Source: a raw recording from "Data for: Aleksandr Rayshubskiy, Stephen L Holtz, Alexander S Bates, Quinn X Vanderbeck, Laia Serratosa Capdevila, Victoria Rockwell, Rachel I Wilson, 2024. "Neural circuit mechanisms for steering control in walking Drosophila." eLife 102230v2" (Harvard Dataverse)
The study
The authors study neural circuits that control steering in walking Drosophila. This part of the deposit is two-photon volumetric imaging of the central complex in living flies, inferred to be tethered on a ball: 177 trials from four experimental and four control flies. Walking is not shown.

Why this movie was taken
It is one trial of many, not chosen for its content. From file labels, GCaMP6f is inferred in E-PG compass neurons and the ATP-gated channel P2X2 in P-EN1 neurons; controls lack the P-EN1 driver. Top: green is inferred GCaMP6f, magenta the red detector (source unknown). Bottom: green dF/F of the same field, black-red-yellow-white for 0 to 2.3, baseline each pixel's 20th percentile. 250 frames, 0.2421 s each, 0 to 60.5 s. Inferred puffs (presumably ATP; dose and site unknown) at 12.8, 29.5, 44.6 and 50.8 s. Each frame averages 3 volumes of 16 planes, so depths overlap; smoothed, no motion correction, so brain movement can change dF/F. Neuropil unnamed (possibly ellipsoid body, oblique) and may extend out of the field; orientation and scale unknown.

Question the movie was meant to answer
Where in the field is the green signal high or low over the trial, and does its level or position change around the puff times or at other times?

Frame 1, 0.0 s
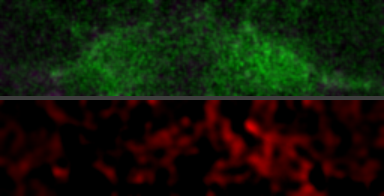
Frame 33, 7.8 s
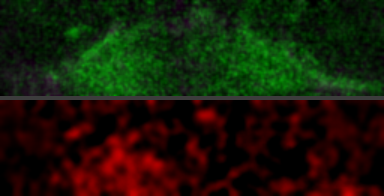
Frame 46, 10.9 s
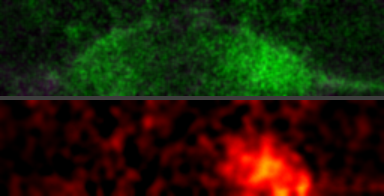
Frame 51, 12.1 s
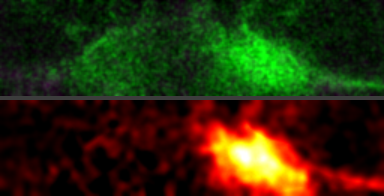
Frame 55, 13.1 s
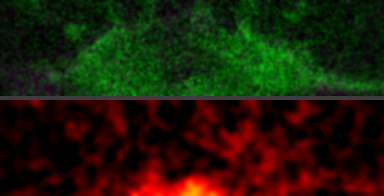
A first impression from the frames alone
The margin fibre seems to light up before any puff, when activity passes the midline edge. Seen: at 5.1 and 6.8 s a short streak of moderate dF/F lies on the usual lobe's outer margin. It is almost exactly where the looping fibre brightens after puffs (13.6, 31.1 s). At that time activity sits at the cut-off edge in the opposite lobe, having just passed the midline edge, and the usual lobe is quiet. The notes treat the fibre mainly as a companion of the puff-evoked focus. Inference: if this streak is the same fibre, it reports bump position and is not a direct ATP effect. Caveat: at 6.8 s the exiting process also shows a streak, so a small brain shift could contribute.

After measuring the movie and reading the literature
Pre-puff streak: largely brain movement, remainder unresolved
A faint streak at the edge of the fly's compass region before any chemical puff is more than half explained by brain movement, and the small remainder is not specific to where the heading signal then was, although in one control fly the same kind of margin does brighten with the heading signal without effective puffs.

The tests this claim needs come first. One, does the streak survive motion correction? In part. Two, is it specific to the bump at the midline edge? In this movie, no. Three, does it recur in the same fly without puffs? That could not be run: the one no-puff trial available shows no bump. Depth correction was also impossible.

The streak is visible at 4-7 s, while the brain was displaced by about 2 px in x and up to 2.3 px in y. A static image moved by the measured shifts, with no activity, draws a streak on the same margin and gives about 56% of the apparent rise. Of the two cited moments, 6.8 s is mostly motion. 5.1 s is not: frame 22 has the highest fibre weight of 146 frames away from puffs. Over frames 17-31 the weight is about a tenth of the post-puff value, above every displaced template and absent from the red channel, though using single puffs as template it falls as low as 0.040 with 3 of 15 frames above the quiet range.

Specificity fails. In 6 of 11 visits to the usual lobe, when the midline edge was quiet, the fibre weight was as large or larger. It does not decline as the bump leaves the midline edge, its puff-free correlation with the edge is 0.19 (0.07 in low-motion frames), and its size is half what the puff relation predicts. After the 4 puffs, fibre and edge do rise together, one frame apart, but that cannot separate bump from ATP.

The better evidence is elsewhere. In a control fly lacking the P-EN1 driver, 8 of 8 bump visits beginning more than 3 s after a puff raised the margin on that side, by 0.13 on average; none of 26 displaced regions did as much, and the mirrored margin did not follow. This is one fly and one movie. The region is near the bump, the partial correlation is 0.26, and averaging 16 depths could mix fibre with neuropil. fly17 offers 0 and 1 comparable visits, the one without a rise.

E-PG cells each join a wedge to bridge and gall (PMC5440168, PMC9477501), and the source paper reports that the bump moves spontaneously, in controls too. A margin process following the bump is therefore expected. Seen: a streak, largely movement, with a small remainder. Untested: which cell it belongs to and what drives it. Volume averaging, smoothing and the absence of motion correction could have produced most of it.

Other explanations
1. Movement explains everything, including depth shifts that cannot be corrected: about 30%. For: simulated streak, frame 29, usual-lobe weights unrelated to the edge. Against: frame 22, red channel flat, displaced templates.
2. Scattered or overlapping light and imperfect lobe subtraction, so the weight tracks any nearby activity: about 20%. For: 6 of 11 usual-lobe visits; each frame averages depths. Against: the usual lobe is quiet in frames 17-31.
3. Residual ATP from an earlier trial or a direct ATP effect: about 5%. For: the previous trial's last puff is unknown. Against: no puff logged before 12.8 s; P2X2 is driven in PEN1, not E-PG; the control fly's margin rises without the driver.

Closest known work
PMC5440168 (opened), nearest: E-PG cells have arbors in ellipsoid-body wedges and project to bridge and gall; the bump is predicted to appear in the bridge in synchrony; E-PG calcium was imaged in the gall while activating P-EN. Same: the wedge signal is expected in the cell's other processes. Differs: no ellipsoid-body margin fibre in the passages read.
PMC9477501 (opened): each E-PG joins one wedge to one bridge glomerulus and the gall; anatomy only.
PMC6283239 (opened): E-PG nomenclature with gall projection; anatomy only.
PMC12279373 (opened): source; bump jumps and spontaneous movement, sectors only.
PMC6150698 (found, a check, not opened).
Left as new: only that a margin process can be seen following the bump in one control fly, as expected from the anatomy.

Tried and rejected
- Raw dF/F streak as evidence: rejected, static motion makes a similar one.
- Fibre dark when the bump is in the usual lobe: rejected; 6 of 11 visits give weights of 0.097-0.204. The flank-subtracted trace dips then only because the inner flank brightens.
- Fibre against edge over puff-free frames: r 0.32 in the first fit, 0.19 and 0.07 (low motion) once the fit window excludes the bottom edge.
- Block test: 0 of 61 overlapping blocks exceed the window, but only about 4 are independent.
- fly17 as independent support: correlations 0.49 and 0.18 away from puffs (partial 0.37 and 0.08), but only 0 and 1 countable visits, so not used.
- fly23 trial 24: no bump, r -0.06 uninformative.
- Repeated frames: none.
- Not runnable: z correction and pooling of all this fly's trials.

